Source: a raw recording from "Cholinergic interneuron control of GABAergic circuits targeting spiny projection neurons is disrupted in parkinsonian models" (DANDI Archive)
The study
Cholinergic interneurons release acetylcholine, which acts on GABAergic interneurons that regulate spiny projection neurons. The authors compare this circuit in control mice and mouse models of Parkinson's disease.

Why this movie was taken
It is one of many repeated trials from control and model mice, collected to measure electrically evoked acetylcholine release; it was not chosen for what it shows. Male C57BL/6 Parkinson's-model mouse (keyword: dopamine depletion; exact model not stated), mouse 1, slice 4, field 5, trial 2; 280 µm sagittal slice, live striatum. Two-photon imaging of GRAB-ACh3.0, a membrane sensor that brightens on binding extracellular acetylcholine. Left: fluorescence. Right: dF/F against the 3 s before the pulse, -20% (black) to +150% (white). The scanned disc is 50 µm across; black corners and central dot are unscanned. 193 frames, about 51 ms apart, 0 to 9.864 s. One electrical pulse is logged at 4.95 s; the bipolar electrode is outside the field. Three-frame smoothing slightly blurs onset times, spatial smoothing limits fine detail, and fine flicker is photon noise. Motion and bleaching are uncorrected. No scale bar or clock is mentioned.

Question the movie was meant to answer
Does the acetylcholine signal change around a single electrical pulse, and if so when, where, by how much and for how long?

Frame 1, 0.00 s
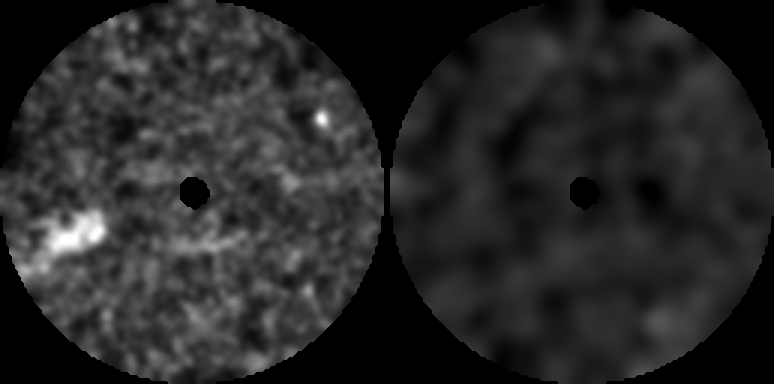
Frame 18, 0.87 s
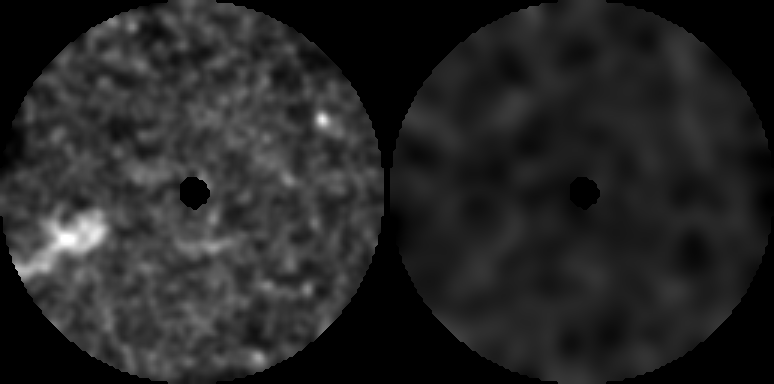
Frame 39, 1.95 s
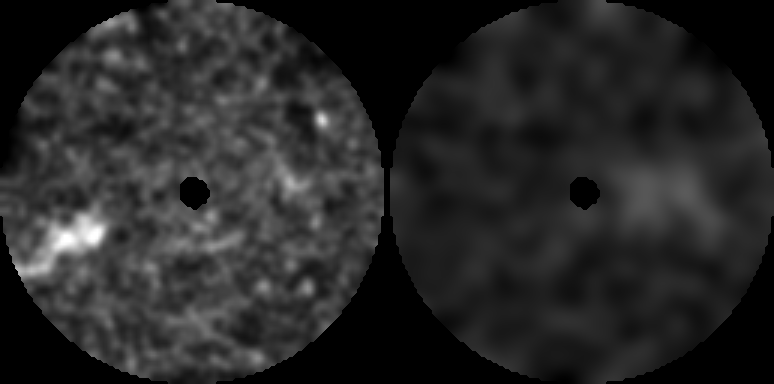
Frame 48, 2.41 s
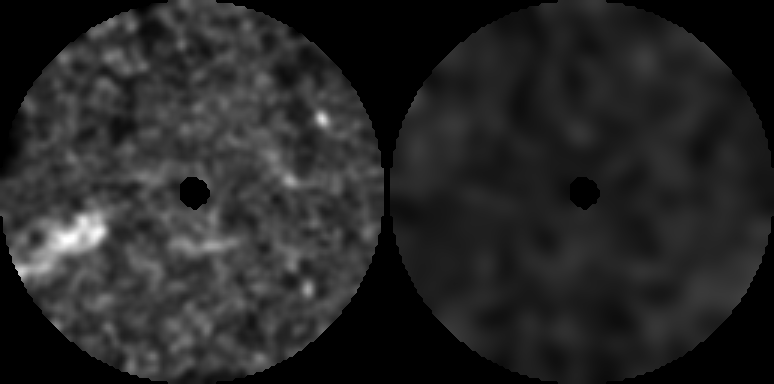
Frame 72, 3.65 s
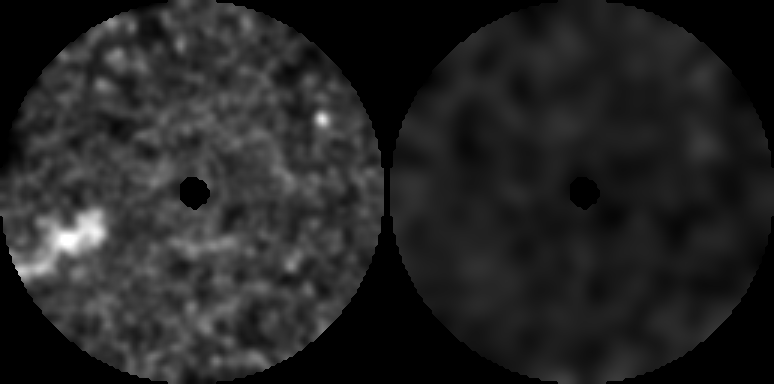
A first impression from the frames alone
Local spontaneous acetylcholine release about 3 s before the pulse. Frames: the patch rises about 30% above baseline at 1.95-2.00 s and is almost gone by 2.41 s, while the far side of the disc stays flat and the fixed bright landmarks do not move. Knowledge: cholinergic interneurons fire spontaneously in slices and their axons branch densely. Inference: one axon branch, or a few varicosities, released enough transmitter to be seen without averaging. This matters because most of the record is silent, and the event falls inside the baseline window of an evoked-release experiment.

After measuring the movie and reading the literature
A brief, local acetylcholine puff without stimulation
About three seconds before the electrical pulse, one patch roughly 14 µm wide in this striatal slice lit up by about a third for a few tenths of a second, most likely because nearby cholinergic nerve fibres released acetylcholine on their own, something already reported in slices; it was seen once, in 1 of 6 movies.

What is missing comes first: no tetrodotoxin, non-binding sensor, cell recording or unsmoothed frames are available, so ligand and source stay unproved. One clear event was found, in 1 of 6 movies.

Striatal cholinergic interneurons fire spontaneously in slices and have dense axons (established knowledge), so a sensor for acetylcholine should sometimes light up without a stimulus. At about 1.93 s a patch beside the centre brightened and faded within about half a second, while the opposite side stayed flat. The peak was 34% in the change panel and 40% in the fluorescence panel, about 11 times the baseline scatter; its half-maximum area equals a disc 13.8 µm across.

Could processing have made it? The three-frame smoothing cannot: a single-frame flash fits twelve times worse than a decaying step. The dF/F calculation cannot, since the raw-intensity panel shows it. Smoothing does widen the patch by about 1 µm and blurs onset. No negative event in this movie is half as large. A glitch in a spiral scan would paint an arc. Against this reading, the elongated structure moved 0.25 µm at onset, though it was nearly back at the peak.

The decay, 0.18 s, overlaps that of the evoked response in the same pixels, 0.23 s, with wide intervals.

The patch seems to spread outward. In all six movies the evoked response also appears later at the rim than at the centre, as scan order would give. After allowing for that, the outward delay is not significant but slow spread is not excluded, and a 5 µm rightward drift remains.

The other five movies hold no such event, although the same event injected into them was found 20 of 20 times in each; at half size only 11-20 of 20, so smaller events may be missed. Two weaker rises occur later in this movie. With one control movie, nothing can be said about disease.

The best explanation is spontaneous acetylcholine release from nearby cholinergic axons (about 80%). Single sites spread acetylcholine by under 1 µm in print, so many sites may have taken part; that is inference.

The source paper measures only evoked responses, and its one-second baseline begins after the event ended. Spontaneous acetylcholine events in striatal slices are already known: PMC13174615 summarises them from Liu et al. 2022, which could not be opened. Local dopamine events in slices occur about once a minute. The event is real but of a known kind; what remains new is one example in a Parkinson-model slice.

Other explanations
1. Photon noise: under 1%. 
2. Detector glitch, light leak or scan fault: a brief fault in a spiral scan makes an arc, not a one-sided patch lasting 8 frames; 1-2%. 
3. Motion or focus shift: landmark displaced 0.25 µm at onset but nearly back at the peak, and the opposite side flat; local focus change not fully excluded; about 3%. 
4. Autofluorescent or drifting object: would not be expected to share the evoked decay; 2%. 
5. Acetylcholine released otherwise than by spontaneous interneuron spikes (spike-independent, brainstem axons, laser- or damage-triggered): not testable; about 12%. 
6. A travelling wave or spread crossing the field: onset slope is compatible with zero and with slow spread, and the patch is cut by the edge; undecided, and compatible with the main explanation. 
7. Specific to the Parkinson model: untested; 1 of 5 model movies and 0 of 1 control movie cannot separate the groups.

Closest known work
Nearest opened: PMC13174615. It states that slice imaging showed spontaneous acetylcholine events with 3-4 times smaller spread than the dopamine events that follow, citing Liu et al. 2022 Science (PMC9081985; not in the open collection, a check, so known only second-hand). Same: spontaneous local acetylcholine events in slices. Left as new: at most one more example, in a Parkinson-model slice, in a 50 µm two-photon field, with its size and decay compared with the evoked response. 
PMC10611775 (opened): spontaneous and interneuron-evoked local DOPAMINE events in striatal slices under two-photon, about 1 per minute; acetylcholine waves in vivo. Different transmitter in slices. 
PMC8878708 (opened): model and review, acetylcholine short-range and short-lived. 
PMC7850973 (opened): about 0.75 µm spread at single evoked sites; far smaller than this patch. 
PMC13449880 (opened): GRAB-ACh3.0 in striatal slices, evoked only in the passages read. 
PMC12711930 (opened): local acetylcholine patterns in vivo at about 50 µm. 
PMC11976267 (opened): no matching event in the passages read.

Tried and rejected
Outward travelling release: not supported, not excluded (slope +0.059 frames/µm, 95% -0.055 to +0.090; no reliable decay gradient). My first reading, onset simultaneous across the patch, was too strong and is withdrawn. Single-frame flash: rejected. Contamination of the authors' baseline: rejected. Repeats elsewhere: all candidates in other movies at z 6.0 or less; one viewed and not convincing (other6). Registration and Gaussian fits that failed in a check were redone in a check.

